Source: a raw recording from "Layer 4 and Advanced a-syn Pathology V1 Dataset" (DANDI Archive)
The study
Alpha-synuclein preformed fibrils, which seed Lewy-like aggregates, were injected into mouse primary visual cortex (V1), and neuronal calcium was imaged there in vivo: in layer 4 at 3-6 months after injection, and in a different mouse line at a later stage.

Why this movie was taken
It is one of many runs, visual or spontaneous, collected to follow V1 activity. Live Scnn1a-Cre:GCaMP8s mouse 1780, 5 months after injection; the file does not say whether it received fibrils or was a control. The run is labelled DG, read as drifting gratings; stimulus times are not stored. Two-photon imaging of GCaMP8s, mainly in layer 4 excitatory neurons; it brightens when they fire and does not label aggregates. Left: fluorescence, fixed contrast. Right: dF/F in the same field against each pixel's 30th percentile in this clip, 0% (black) to +72% (white); fine speckle is noise, embossed edges are tissue motion. Raw rate 10 Hz, 4 frames averaged (0.4 s per movie frame), so brief events are blurred. The clip covers 0-59.6 s, raw frames 46-645 of 1500, rigidly aligned; bleaching not corrected. Spatial scale not recorded; the view may be rotated or mirrored. It was not selected for its content and may be uneventful.

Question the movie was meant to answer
Which labelled cells, if any, change in calcium signal during the visual stimulation run, when, and how are these changes distributed across the field?

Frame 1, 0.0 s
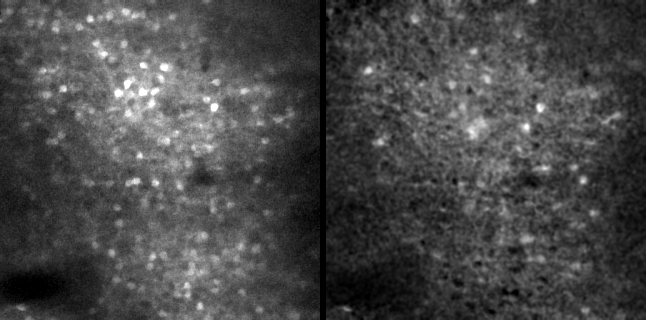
Excitatory neurons, mainly layer 4 cells of primary visual cortex, fill this field. They receive visual drive from the thalamus, amplify it through local recurrent connections and pass it to the upper layers, while inhibitory cells, unlabelled here, limit their firing. Spikes open voltage-gated calcium channels, and GCaMP8s in the soma and neurites brightens as calcium enters. In mouse V1, neurons preferring different grating orientations are largely intermixed, with only weak clustering [PMC4974656], so a grating should recruit a scattered subset. The wider study asks whether alpha-synuclein seeding disturbs this activity; this animal's treatment is unknown, and aggregates would be invisible.

The network is already active at the start. Roughly twenty separate somata stand above their surroundings, including one bright cell to the side of the densest cluster and, nearer the small dark gap, a neighbour raised about as much. Most of the bright cluster shows only modest dF/F, so its brightness probably reflects strong expression or steadily high calcium, which a percentile baseline would hide. The signal between somata is also up by about 17%, and a broader, soft-edged patch beside the cluster is higher still, probably neuropil or out-of-focus cells. The large dark area near the field's edge is probably a blood vessel or its shadow. With no stimulus times, these signals could be visually evoked or spontaneous.

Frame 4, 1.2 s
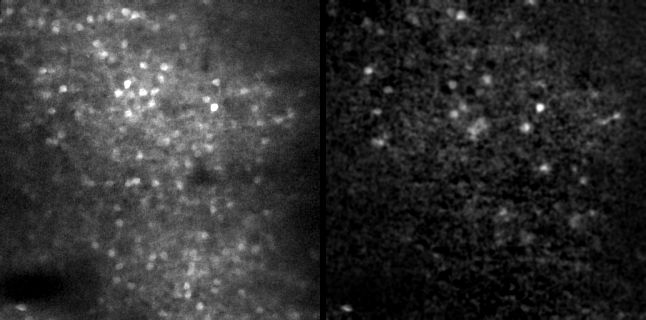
A scattered minority of neurons, roughly thirty, fires in a short overlapping window while the rest of the labelled somata stay close to their surroundings. The bright cell beside the dense cluster rises sharply by 0.4 s, saturates the dF/F scale through 0.8 s and is still strongly raised at 1.2 s, probably reflecting a burst rather than a single spike; its neighbour toward the gap follows nearly the same course. Four separate somata on the far side of the cluster also brighten by 0.4 s and fade by 1.2 s, while a cell near the small dark gap and one at the upper edge peak around 0.8 s. Separate locations and staggered peaks argue against one compact patch being driven together and fit intermixed tuning, though spontaneous firing would look similar.

The diffuse signal between somata drops across the field, from about 19% at 0.4 s to 6% at 1.2 s. This may be a fall in shared neuropil activity; the field also moves by about one pixel at the same moment, which removes the embossing but cannot by itself lower the signal everywhere. The soft patch outlasts that drop, which favours a local source, such as out-of-focus cells, over general neuropil.

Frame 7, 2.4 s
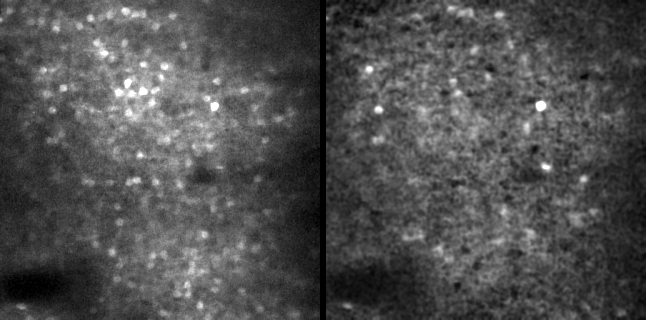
Shared activity in the local network probably rises, while only some neurons fire strongly. The diffuse signal between somata reaches a low around 1.6 s, lifts by 2.0 s and spreads across most of the tissue by 2.4 s. In absolute terms the gain is largest where labelled tissue is brightest, which argues against stray light added evenly, so it probably comes from dendrites, axons and out-of-focus cells receiving or sending common input. As a percentage, though, the vessel-like shadow gains about as much as the tissue, roughly 20%; scattered GCaMP8s light would do this, but so would a change in overall brightness. In layer 2/3 of mouse V1, neuropil responds to gratings and fluctuates coherently over at least 200 micrometres [PMC5519560], so a grating onset is one possible cause and a change in arousal another.

The brightest cell stays at or near saturation through 2.4 s; since GCaMP8s usually decays within hundreds of milliseconds, it is probably still firing repeatedly. The cell beside the gap dims, then brightens again, and a soma on the far side of the cluster that fired at 0.4 s fires again at 2.4 s. The soft patch brightens less than its surroundings and so stands out less, which leaves a partly separate local source likely.

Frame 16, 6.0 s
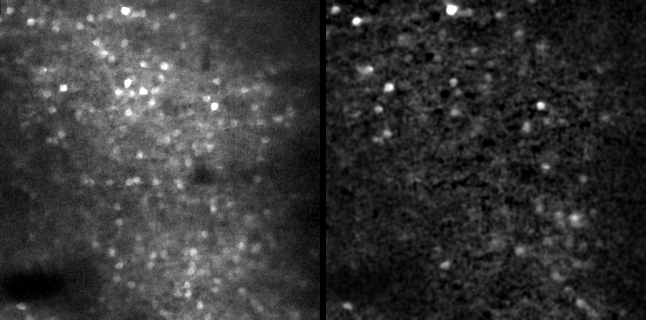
The network reaches broad recruitment, and the active set turns over while shared activity ebbs. Diffuse neuropil signal stays high through about 3.6 s, dips at 4.4 s, recovers by 5.2 s, then halves between 5.6 and 6.0 s. At 5.2 s about forty somata stand above their surroundings, so the second lift comes with real somatic firing. Many somata remain bright through the drop, so their firing is not simply the shared signal leaking into them. Withdrawal of common input, a grating ending or an arousal shift could explain the drop; the cells keep their position and sharpness through it.

A cell near the persistently bright neuron flares at 3.2 s and fades by 4.0 s, while the cell beside the small gap declines slowly. A soma at the upper edge climbs from 2.4 s and saturates by 4.0 s. Two others on the far side of the cluster, well apart, become strong by 4.4 and 5.6 s; all three stay bright at 6.0 s, probably through repeated spiking. A lower soma peaks at 5.2-5.6 s and falls to about half by 6.0 s. One cell in the bright cluster also reaches about 64% at 5.2 s, so that cluster is not uniformly unresponsive. These scattered, staggered responses fit differing tuning to a changing grating, or spontaneous activity.

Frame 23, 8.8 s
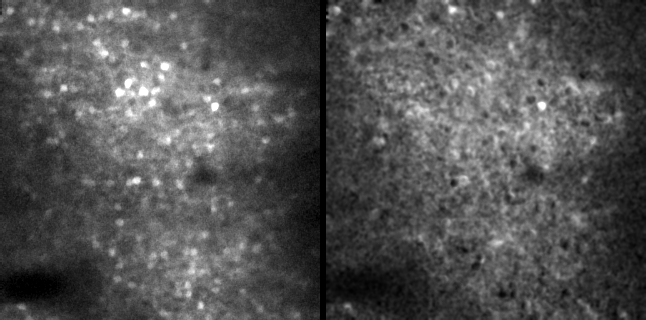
The local network goes through two rises in shared signal that differ in kind. Diffuse neuropil signal lifts at 6.8 s and stays up at 7.2 s, when more than thirty somata stand above their surroundings, then is low at 8.0 s, which fits a brief wave of common input that drives local firing. A cluster cell that was strong at 5.2 s is strong again around 7.2 s. A second upper-edge cell also flares at 7.2 s and fades by 8.0 s, while its saturated neighbour stays strong through 8.8 s.

At 8.8 s the neuropil jumps from about 8 to 21% within one frame, to the level last seen near 3 s, yet only about twenty somata stand out from it. Several cluster cells brighten and the persistently bright neuron saturates again, while many lower cells merely rise less than their surroundings and so appear as dark spots; those spots are still above baseline. The fine outline of the cells is kept and they shift by less than half a pixel, so a large loss of focus is unlikely. Input reaching axons and dendrites without recruiting many local somata is probable, and movement or arousal could supply it; a brief change in overall brightness cannot be excluded.

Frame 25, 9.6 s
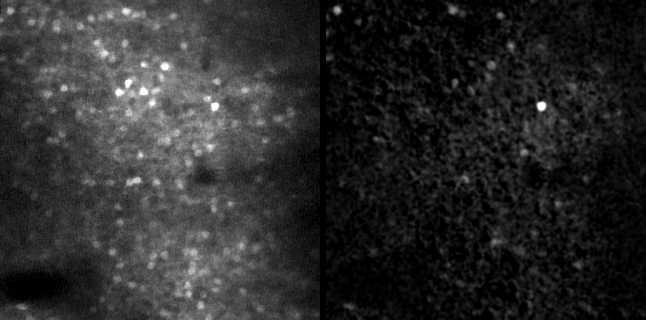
The shared signal collapses as fast as it arose, leaving one neuron clearly dominant. The diffuse neuropil halves by 9.2 s and is only about 4% above baseline by 9.6 s, a fall over several hundred milliseconds that is plausible for GCaMP8s decay after a brief wave of common input. The dark, soma-sized spots thin out as the neuropil falls, as expected if they were cells that had simply not joined the rise. Fine embossing at 9.6 s shows that alignment is imperfect by about half a pixel, too little to create a change this size across the field.

The persistently bright neuron stays saturated throughout, so its firing does not depend on the shared signal. Its neighbour toward the gap, which had been nearly as active, falls from about 60% to 20% over the same frames, so two nearby cells with similar earlier activity now part company. A weak diffuse patch remains between the bright neuron and the small gap, probably local neuropil or out-of-focus cells. Several cells in and near the dense cluster are modestly raised, while the upper-edge neuron that saturated earlier is now only modestly above baseline, so its burst has probably ended.

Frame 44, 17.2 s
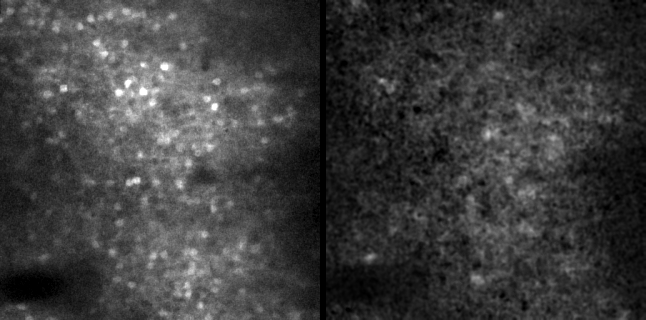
The local network stays mostly quiet for several seconds, then shared signal returns abruptly. Diffuse neuropil signal is very low at 10.8 s and remains weak through 16.4 s, apart from a faint rise around the persistently bright neuron near 13.6 s. That neuron dims by 10.8 s, recovers at 11.6-12.8 s and then weakens through 16.0 s, which fits fewer spikes and intervals between bursts rather than fixed high calcium. At 12.8 s two more cells, one in the dense cluster and one near the upper vessel-like shadow, peak at about 55%, nearly matching it, and fade within a second. A soma on the far side of the cluster peaks at 15.2 s and one at the lower edge brightens modestly, so sparse firing continues.

By 16.8 s the neuropil has risen from about 1 to 12% in a single frame step, most strongly in the central tissue, and it holds at 17.2 s while the bright neuron no longer stands out. The clearest compact signal is a soma between the cluster and the small gap, at about 50%; few other somata join. The gap keeps its depth and the cells their outlines, so a focus shift is unlikely to explain the rise. Shared input from a grating or arousal may be returning, though less strongly than at 8.8 s.

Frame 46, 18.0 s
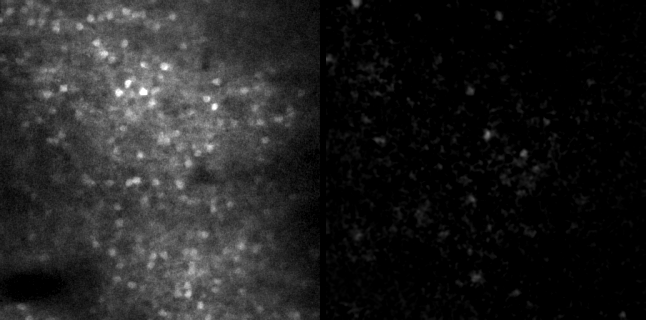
The shared activity that was raised at 16.8-17.2 s ends within about 0.8 s, leaving the network in a sparse state. Diffuse neuropil signal weakens at 17.6 s and is at or below baseline almost everywhere by 18.0 s. That pace fits calcium clearing and GCaMP8s decay after common input stops; the small gap keeps its depth relative to the tissue around it, so a focus change is not needed.

As the shared signal falls, one neuron beside the small gap brightens distinctly at 17.6 s and is weaker but still raised at 18.0 s, which fits a short burst of spikes of its own. A thin streak running from it along the gap appears at 17.6 s and is gone by 18.0 s; it could be a dendrite or a motion artefact at the gap's margin. The soma between the cluster and the gap that led the rise decays more slowly than the neuropil, and one in the lower tissue also persists, so a few cells outlast the shared signal. Whether a grating ended is unknown.

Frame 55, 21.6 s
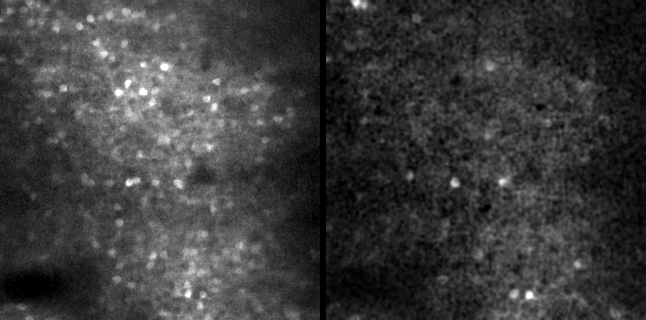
The network stays sparse for about three seconds, handing activity from cell to cell before shared signal returns. One soma in the dense cluster brightens at 19.2 s and fades; the cluster cell that fired at 12.8 s rises at 20.0 s, peaks at 20.4 s and is weak by 20.8 s, consistent with separate short bursts. An upper-edge neuron, briefly raised at 17.6 s, brightens again from 20.0 s and stays strong through 21.6 s, which suggests sustained firing. Faint neuropil signal lifts at 20.0-20.4 s, but by 20.8 s it persists mainly around that neuron.

By 21.6 s neuropil is raised broadly, and a cell at the gap's lower side, already faint at 20.8 s, is strong; it is not the gap-side cell that fired at 17.6 s. In a touching pair farther along that row, one partner was modestly raised at 20.0-20.8 s, whereas the other dominates now, so immediate neighbours probably receive different drive. Two adjacent lower somata also join. These cells remain sharp and the gap distinct, and more somata join than at 16.8 s, so this rise looks like real recruitment. A grating onset could explain it.

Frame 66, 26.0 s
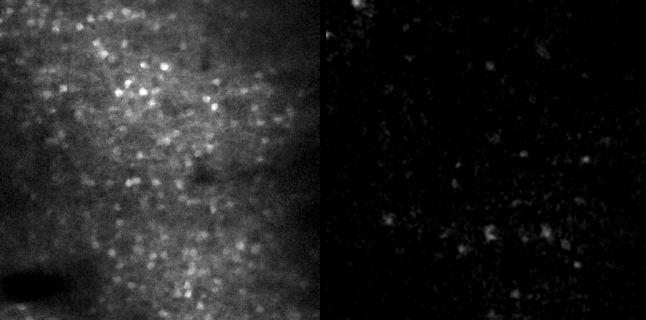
The shared signal fades in steps while individual neurons continue firing in turn. Diffuse neuropil signal is already much weaker by 22.4 s, rebounds at 23.6-24.0 s and again at 24.8 s, and is near zero at 26.0 s. As it falls, the cell at the gap's lower side fades, but its counterpart in the touching pair stays raised through 24.4 s, again showing that some cells outlast common input.

A soma beyond the gap is strong at 22.4 s and fading by 23.2 s, when a very bright neuron at the dense cluster's edge peaks; another cluster cell brightens at 24.4 s as that one declines. The two lower somata stop separately, one before 23.2 s and the other by 24.0 s. Such staggered bursts fit different tuning or spontaneous firing. The upper-edge neuron remains raised, with a rebound at 24.8 s, so its drive is longer-lasting.

From 24.8-25.2 s, several irregular, crescent-like sources in the lower tissue rise to about 20-35% and remain visible at 26.0 s as the neuropil vanishes. The cells around them keep their position and sharpness, so these are probably small groups of somata or processes becoming active rather than a focus shift.

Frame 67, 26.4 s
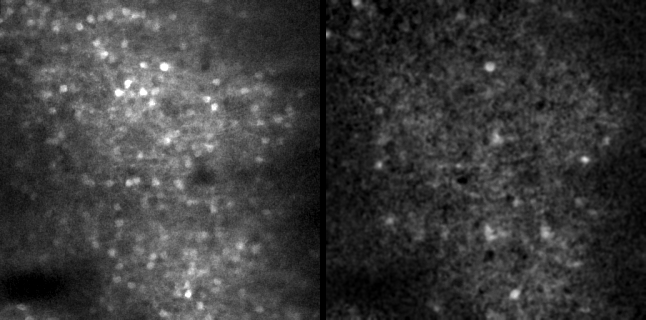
Shared signal returns across the labelled tissue within 0.4 s, reversing the low state at 26.0 s. Diffuse neuropil brightens modestly, by about 11%, from the cluster down through the lower tissue, which fits common input reaching many dendrites and axons at once. A grating onset or a rise in arousal could supply that input.

A few neurons rise well above this background: a bright cell at the dense cluster's edge, a soma near the lower edge and one beyond the small gap. These three stay compact at about 50-57%, so they are probably firing, whether visually driven or spontaneously. The crescent-like sources in the lower tissue strengthen with them, to nearly 50%, as real activity would.

Small dark spots open in the lower tissue and at one partner of the touching pair. That partner is close to its own baseline and no dimmer than at 26.0 s; it simply does not join the rise, and most other spots are also somata that gain less than their surroundings. The field does not shift measurably, so these spots reflect neurons left out of the wave rather than cells leaving the imaged plane.

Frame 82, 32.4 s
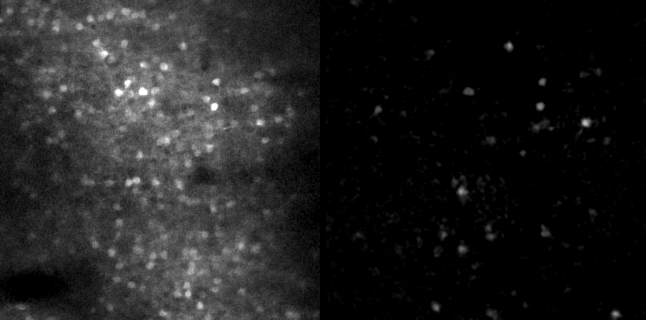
The network builds to a strong, shared response that recruits many neurons and then drops to sparse firing. The neuropil rise at 26.4-26.8 s has weakened by 27.2 s. At 28.4 s a neuron beyond the small gap fires strongly while the neuropil is only moderately raised, so this cell's drive comes ahead of the larger wave.

By 30.4 s neuropil is raised broadly, and more than thirty somata stand out, about twice the number at 28.8 s. They include the gap-side cell that fired at 17.6 s, a saturated neuron beside the dense cluster, and the lower sources that had looked crescent-like and now reach about 70%. They stay compact and the gap distinct, favouring real recruitment over a focus shift. A grating onset or arousal could supply the input. Many of these cells remain strong at 31.2 s as neuropil ebbs.

By 32.4 s neuropil is below baseline almost everywhere and the gap-side cell is nearly back to baseline. Two neurons beside the cluster and several lower somata stay modestly raised, while a cluster cell, one near the upper vessel-like shadow and, most strongly, one out beyond the bright neuron are distinct, having brightened from about 32.0 s. Common input has probably ended.

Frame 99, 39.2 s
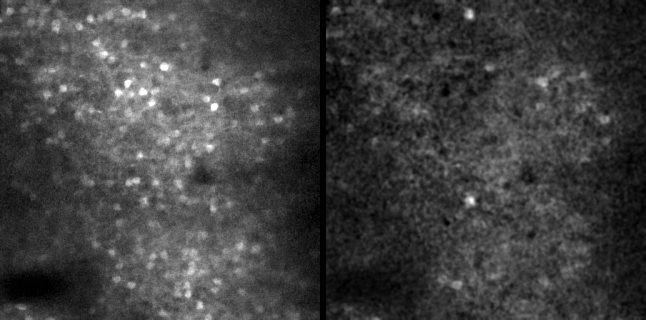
The network falls almost silent, then shared activity builds again after a few isolated responses. At 33.6-34.0 s nearly every soma and the neuropil are below baseline, with total fluorescence about 20% under its usual level. Somata stay sharp, and their fine contrast falls by only about 7%, less than the diffuse signal; an even loss of illumination would lower both alike, so withdrawn neuropil input probably explains much of this trough, with some dimming still possible.

Fluorescence recovers within one frame at 34.4 s. By 34.8 s neuropil lifts weakly, and a soma on the far side of the cluster brightens with a short streak, either a process or motion. The neuron near the upper vessel-like shadow is raised at 36.0 s and weaker at 36.8 s. Neuropil is faint and uneven through 38.0 s, favouring first the upper tissue and then the lower, which suggests regional input, since overall brightness changes would not move about.

By 39.2 s neuropil rises broadly. A soma below the touching pair, weakly raised from 36.8 s, becomes strong by 38.8-39.2 s, as does an upper-edge cell. Grating onset or arousal are possible causes. One bright cluster cell stays at or just below its baseline while the field holds its position, so it was probably left out of the wave.

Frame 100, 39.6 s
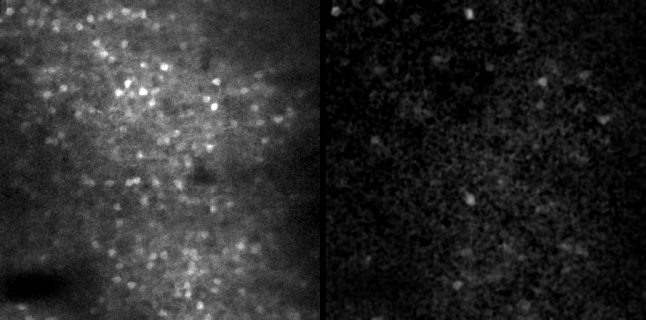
The network drops from shared activity back to sparse firing within 0.4 s. Diffuse neuropil signal falls from about 13 to 4% across the field, to baseline or below around the dense cluster, with a faint remainder in the central and lower tissue. Common input has probably ended, since GCaMP8s can decay substantially in this time; the cells keep their sharpness and position, so a focus shift is unlikely, though some even dimming remains possible.

Several scattered neurons outlast it. The upper-edge cell stays raised, as do the neuron beside the dense cluster that saturated at 30.4 s, a soma near the lower edge and, more weakly, one on the far side of the cluster, while the cell below the touching pair dims but remains distinct. Their persistence fits continued spiking or slowly clearing calcium from a recent burst. The last cell now looks elongated, through slight movement or a process. A corner soma at the upper edge, already about as bright at 39.2 s, becomes distinct as the neuropil falls, so its signal is unlikely to be shared background alone; visual and spontaneous drive remain indistinguishable.

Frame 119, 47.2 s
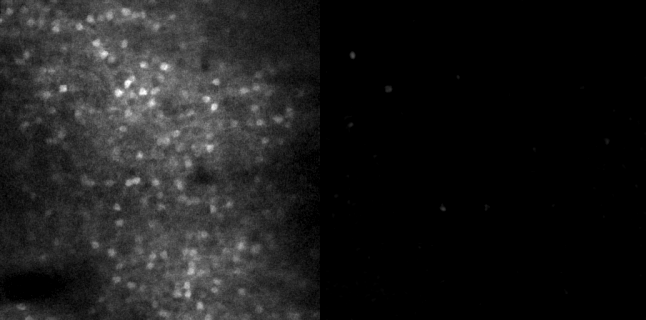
The network sinks, takes one short wave, and then leaves a few neurons firing in turn. Neuropil fades after 40.4 s and by 42.0 s nearly the whole field is below baseline, leaving only faint somata. Somata still look compact, so withdrawn common input is plausible, but even dimming could deepen a trough this widespread.

Shared signal then jumps to about 9% at 42.8 s and is gone by 43.2 s. A neuron near the field margin, well away from the dense cluster, starts just ahead of it at 42.4 s, as does a soma beyond the touching pair; a cluster cell joins at 42.8 s and a lower soma is strong only at 42.8-43.2 s. The margin neuron then peaks again at 44.8 and 46.4 s, fading by 47.2 s, which fits repeated bursts, and the cluster cell also fires beyond the wave, whereas the soma beyond the touching pair weakens within about a second. Brief grating or arousal drive could have started this set, but the later peaks come with almost no neuropil. A neuron between the margin cell and the cluster appears at 46.0 s and outlasts most others.

Faint neuropil favours the lower tissue at 43.2 s, the upper at 44.8 s and the lower again at 46.0 s, suggesting regional input. It vanishes by 47.2 s; no grating can be inferred.

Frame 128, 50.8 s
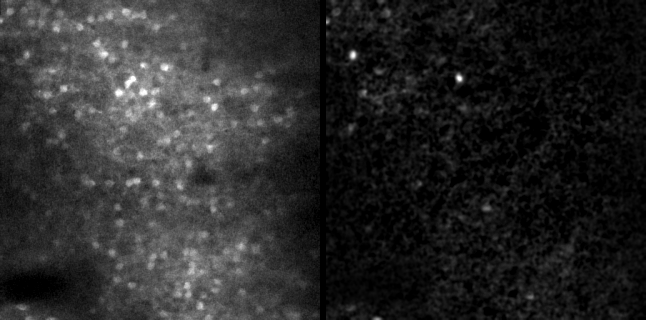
The network sinks to another deep quiet, then shared activity and two strong neuronal responses return together. The margin neuron that fired earlier weakens through 48.8 s, and by 49.6 s almost nothing in the field exceeds baseline. Somata remain compact, so withdrawn input is plausible, but here the fine contrast of the cells falls almost as far as the diffuse signal, by 13% against 17%, so even dimming or bleaching probably contributes more than in the trough near 34 s.

Signal returns within one frame at 50.0 s, and by 50.4 s neuropil is about 9% above baseline, most clearly in the lower tissue. The vessel-like shadow recovers by a similar percentage, so part of this step is probably a return of overall brightness. The margin neuron and a dense-cluster cell rise far beyond it, from near zero to about 60%, approach saturation by 50.4 s and stay strong at 50.8 s as neuropil ebbs, which fits bursts of their own. A soma in the central tissue, lower than the touching pair and toward the gap, also outlasts the wave, while its neighbour fades.

The field holds its position to within about 0.2 pixel through the rise, so sideways brain movement does not explain it. Arousal or a grating onset remains possible.

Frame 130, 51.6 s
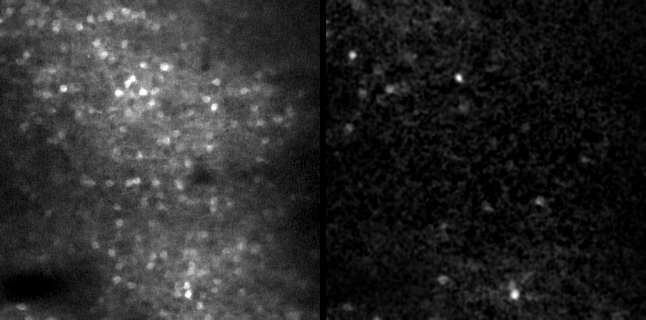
The network passes through a second, short wave of shared activity that recruits new neurons as others continue. Neuropil lifts to about 13% across both the upper and the lower tissue at 51.2 s, then is back near 4% by 51.6 s. Common input is plausible, from a grating or arousal. The few dark soma-sized spots at 51.2 s are mostly cells still at or above baseline that gained less than their surroundings, and the field does not shift, so motion is unlikely to have made this wave.

The margin neuron and the dense-cluster cell stay strong through both frames, with the margin neuron weakening slightly, so their firing does not track the wave. Near the lower edge, two adjacent somata brighten together at 51.2 s; by 51.6 s one is saturated and the other much weaker, suggesting that only one keeps firing. A ring-shaped lower soma, consistent with GCaMP8s excluded from the nucleus, and a cell between margin and cluster peak at 51.2 s and fade. The central soma that outlasted the earlier wave wanes while a cell on the gap's far lower side becomes distinct.

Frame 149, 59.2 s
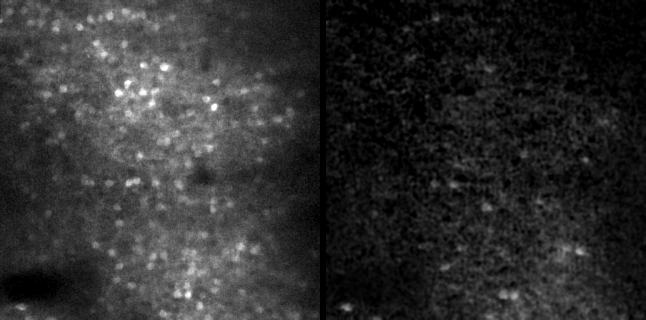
The network falls quiet as the earlier bursts end, then shared activity returns with a different set of neurons. The margin neuron and dense-cluster cell weaken by 52.8 s, when the saturated lower-edge soma has also faded, consistent with calcium clearing after firing stops. Neuropil is nearly absent at 54.0 s, then lifts at 54.4-55.2 s, peaking at 54.8 s at about 13% in the lower tissue but only 3% in the upper, and the lower-edge soma fires again with it. By 56.8-57.6 s it has vanished. So uneven a rise cannot be a change in overall brightness and points to regional input, although even dimming may deepen the troughs on either side.

By 58.0 s neuropil is raised again, twice as strongly in the lower tissue, and an upper-edge cell, a lower cell and the central soma that outlasted the 50.4 s wave stand out. At 58.8-59.2 s the upper tissue has quieted while the lower stays raised. The lower-edge neuron is active once more, now beside a different neighbour, so local partnerships are not fixed. Paired bright and dark edges at the touching pair suggest slight displacement, so part of its rise may not be firing. Grating onset and arousal remain indistinguishable.

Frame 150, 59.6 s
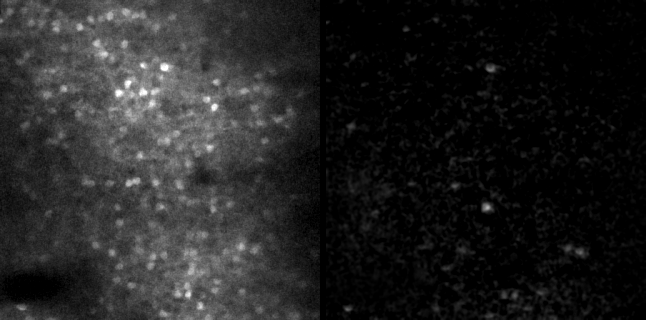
The network's shared activity ends within 0.4 s, leaving the clip in the sparse state it has returned to repeatedly. Neuropil drops to baseline or below across most of the field, with only a faint remainder away from the dense cluster. Common input has probably stopped, though somata stay compact and even the speckle thins, so uniform dimming may exaggerate the fall.

The central soma that also outlasted the 50.4 s wave strengthens, from about 31 to 40%, as its surroundings darken, which a field-wide dimming cannot produce, so it is probably still firing. It lies close to, but is not, the cell below the touching pair that fired at 39.2 s, which is now silent. A bright cell at the dense cluster's edge also becomes distinct, but its uneven, crescent-like signal leaves room for slight movement. Two adjacent lower somata persist more weakly, while the lower-edge pair falls by about half and a cell beyond the small gap fades close to baseline, consistent with calcium clearing after spiking slows. The active cells remain scattered, but without stimulus times their drive cannot be assigned to gratings.

